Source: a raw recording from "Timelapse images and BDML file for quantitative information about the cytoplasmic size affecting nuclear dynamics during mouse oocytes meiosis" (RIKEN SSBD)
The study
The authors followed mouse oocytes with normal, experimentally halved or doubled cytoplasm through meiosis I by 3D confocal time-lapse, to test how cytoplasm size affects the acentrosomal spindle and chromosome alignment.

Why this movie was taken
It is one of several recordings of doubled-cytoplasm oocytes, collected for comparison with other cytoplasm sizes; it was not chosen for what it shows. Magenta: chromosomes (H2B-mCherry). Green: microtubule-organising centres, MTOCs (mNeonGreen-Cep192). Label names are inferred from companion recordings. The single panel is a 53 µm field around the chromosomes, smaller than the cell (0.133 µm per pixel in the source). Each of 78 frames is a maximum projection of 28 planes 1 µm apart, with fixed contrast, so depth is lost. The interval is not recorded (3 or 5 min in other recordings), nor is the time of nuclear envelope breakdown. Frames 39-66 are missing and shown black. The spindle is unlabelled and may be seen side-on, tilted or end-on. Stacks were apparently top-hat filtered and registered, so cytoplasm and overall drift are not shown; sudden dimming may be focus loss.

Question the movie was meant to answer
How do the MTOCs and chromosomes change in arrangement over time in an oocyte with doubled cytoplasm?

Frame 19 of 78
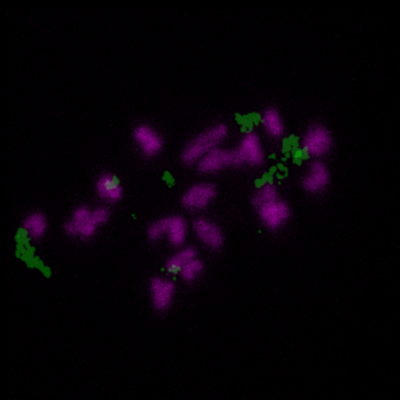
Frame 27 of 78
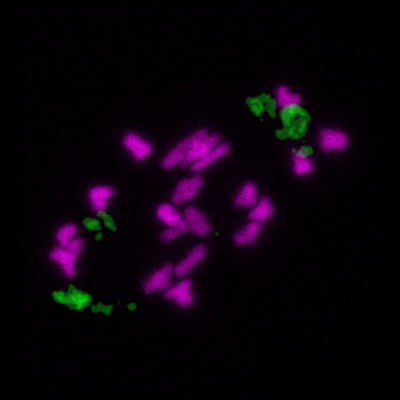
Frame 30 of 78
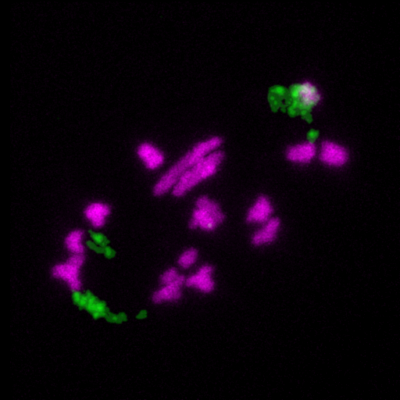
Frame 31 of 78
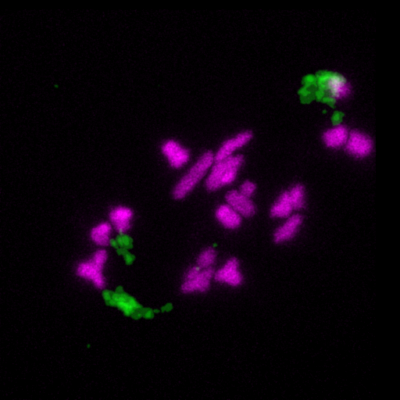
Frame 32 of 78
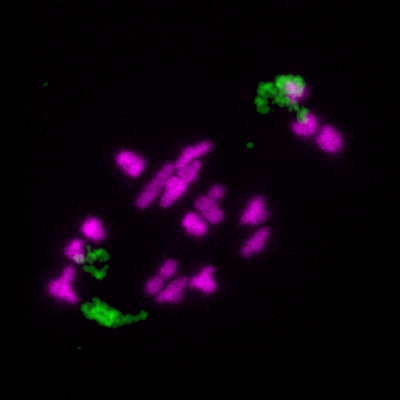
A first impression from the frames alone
Bivalents scatter from pole to pole, some beyond the poles, although the MTOCs are already sorted in a bipolar way. Seen: chromosomes spread along the whole MTOC axis by frame 19. From about frame 22 two crude poles exist, yet two or three bivalents stay beside or beyond the denser pole through frame 38, and others crowd the opposite pole. By frame 67 none remains at a pole. Known: in normal mouse oocytes bivalents usually gather centrally as the spindle elongates, and pole-to-pole scatter has been reported with excess HSET. Inference: outward MTOC movement may outrun chromosome gathering when the cytoplasm, and so the supply of motors and microtubules, is large relative to one chromosome set. Recovery would then need late capture by the opposite pole. This oocyte is the widest case among the companion recordings, so it may be an outlier.

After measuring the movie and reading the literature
Chromosome pairs scatter pole to pole before aligning
In this double-sized mouse egg cell the paired chromosomes spread along the whole forming spindle, a few sitting at or just past its ends, before gathering in the middle, but three other double-sized cells and one normal-sized control do much the same over a smaller distance.

Tests that are missing or negative come first. A size effect needs several time-matched controls, 3D positions and known frame intervals; there is one sparsely deposited control and none of the rest. The refuter named by the first reader, scatter in a control, is largely met. Normalising the spread to each oocyte's own plate also came out against a size-specific effect: the control's ratio, 1.74, lies within the doubled range of 1.64-2.14.

The observation itself holds. In this one oocyte the chromosome set lengthens from 17-18 µm at frames 5-6 to 42 µm at frame 19, peaks near 45 µm at frame 33, and is 23-25 µm long once a plate is seen at frames 67-77. From frame 22 two MTOC masses hold 83-99% of nearby Cep192 signal, 31-38 µm apart, much as with the later plate. Yet 5-9 of about 21 objects lie in the end fifths of the axis, against none at frames 67-73. Strictly beyond a pole centre there are one to four, mostly by 1-3 µm. Most are better called beside the pole.

Polar bivalents are round and central ones are elongated along the axis; at frame 38 an elongated one has come away from the upper group. That polar bivalents are attached to one pole only is untested, and their recovery falls in missing frames 39-66.

All three other doubled oocytes scatter, and so does the electrofusion control, so the count is 5 of 5. Two doubled oocytes (L12, L5) and the control have more objects beyond their poles than main does. What favours a size effect is absolute extent: 44.7, 33.0, 36.7 and 35.3 µm in four doubled oocytes against 29.3 µm. Sampling one frame in six does not remove this, and the control is more compact at 24-30 frames after the tightest stage if intervals match. The main oocyte is the widest of four.

Projection cannot produce 40 µm spans from a 28 µm stack, but it could make some bivalents look slightly beyond a pole, and tilt could shorten any span.

The best account is an ordinary prometaphase stage in these recordings, perhaps scaled up with the spindle. The probable source paper, Kyogoku and Kitajima 2017, could not be read. The nearest opened paper, PMC5797964, reports pole-to-pole scatter after HSET overexpression with lasting misalignment, and occasional polar chromosomes in unmanipulated oocytes. What is left is a new setting for a known kind of event.

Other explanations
1) Large cytoplasm makes MTOC separation outrun gathering (first reader). For: in main the pole separation is already final while 5-9 bivalents are polar; 4 of 4 doubled spans exceed the control, also after 1-in-6 sampling. Against: the control also scatters, has more objects beyond its poles, and its spread relative to its plate lies within the doubled range (1.74 against 1.64-2.14). About 25% as a size-specific cause.
2) Excess-HSET-like early bipolarisation. For: PMC5797964 describes scatter pole to pole. Against: there it occurs at NEBD+1h30 with lasting misalignment; here plates form with no bivalents at the poles. HSET level is untested. About 7%.
3) Projection: polar bivalents are really mid-spindle at another depth. For: depth is lost. Against: spans of 40-45 µm exceed the 28 µm stack; the pattern holds over frames 19-38 while the axis turns in-plane; polar and mid bivalents differ in shape (though round could also be end-on). About 5% for the scatter, about 35% for 'beyond', mostly 1-3 µm with about 4-8 µm lateral offset.
4) Manipulation, expressed Cep192 or light widens scatter in all oocytes. All five were manipulated and labelled; no unmanipulated movie was available. About 25% as a contributor.
5) Individual variation: main is the widest of four doubled oocytes by 8 µm. About 60% for its extra extent.

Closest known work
PMC5797964 (passages read): nearest. Same: chromosomes scattered from pole to pole along an extended spindle, some near poles, in mouse oocyte MI; it also says polar chromosomes occur occasionally in unmanipulated oocytes. Differs: the cause is HSET overexpression, scatter is at NEBD+1h30, misalignment persists to anaphase, and controls are described as gathered centrally. Left as new: only that transient scatter is seen in 4 doubled oocytes and 1 electrofusion control without added HSET.
PMC4501430 (passages read): MTOC redistribution; failed fragmentation gives transient monopolar or asymmetric spindles and delayed congression. Differs: molecular perturbation, no size change.
PMC12457643 (passages read): same labels, MTOC bipolarity and alignment; uses KIF11 dosage.
PMC12214816 (passages read): relative timing of bipolarisation and attachment; cites large cytoplasm for a weak checkpoint; no doubled oocytes in the passages.
PMC7253481 (passages read): kinetochore-dependent slow bipolarisation; no size change.
PMC6168266 (passages read): Plk4 excess accelerates spindle assembly; no scatter passage found.
PMC12800424 (passages read): DNA-to-cytoplasm ratio in embryos, not oocyte MI.
PMC5716262 (attempted, not in open collection).

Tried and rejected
Two-cluster k-means poles gave 10-20% of chromosome area outside the poles in main at most scattered frames, and about 50% in L12 and L5; stray mid-spindle MTOCs pull those centroids inward, so I used dominant MTOC masses instead. That fails where MTOCs are dispersed (L11 poles hold 51-74%, L5 frame 39 26%, control frame 3 28%), so beyond-pole counts there, and to some extent at control frames 4-5 (69-73%), are rough. Span and rg do not depend on MTOCs. Check: beyond-pole counts are 0 on visible plates (main 67-73, L11 50-60, control 9 and 11). 
Tested whether sparse sampling explains the shorter control: no. Tested whether the difference survives normalising to the plate: no. Slower gathering in doubled oocytes at +24-30 frames is seen, but the intervals are unrecorded and the control's total scattered period is similar, so delay is not claimed. Control frame 8 is probably tilted or end-on (ring). Control saturation may merge objects and enlarge its mask. The control's own tilt could shorten its projected span; untested.

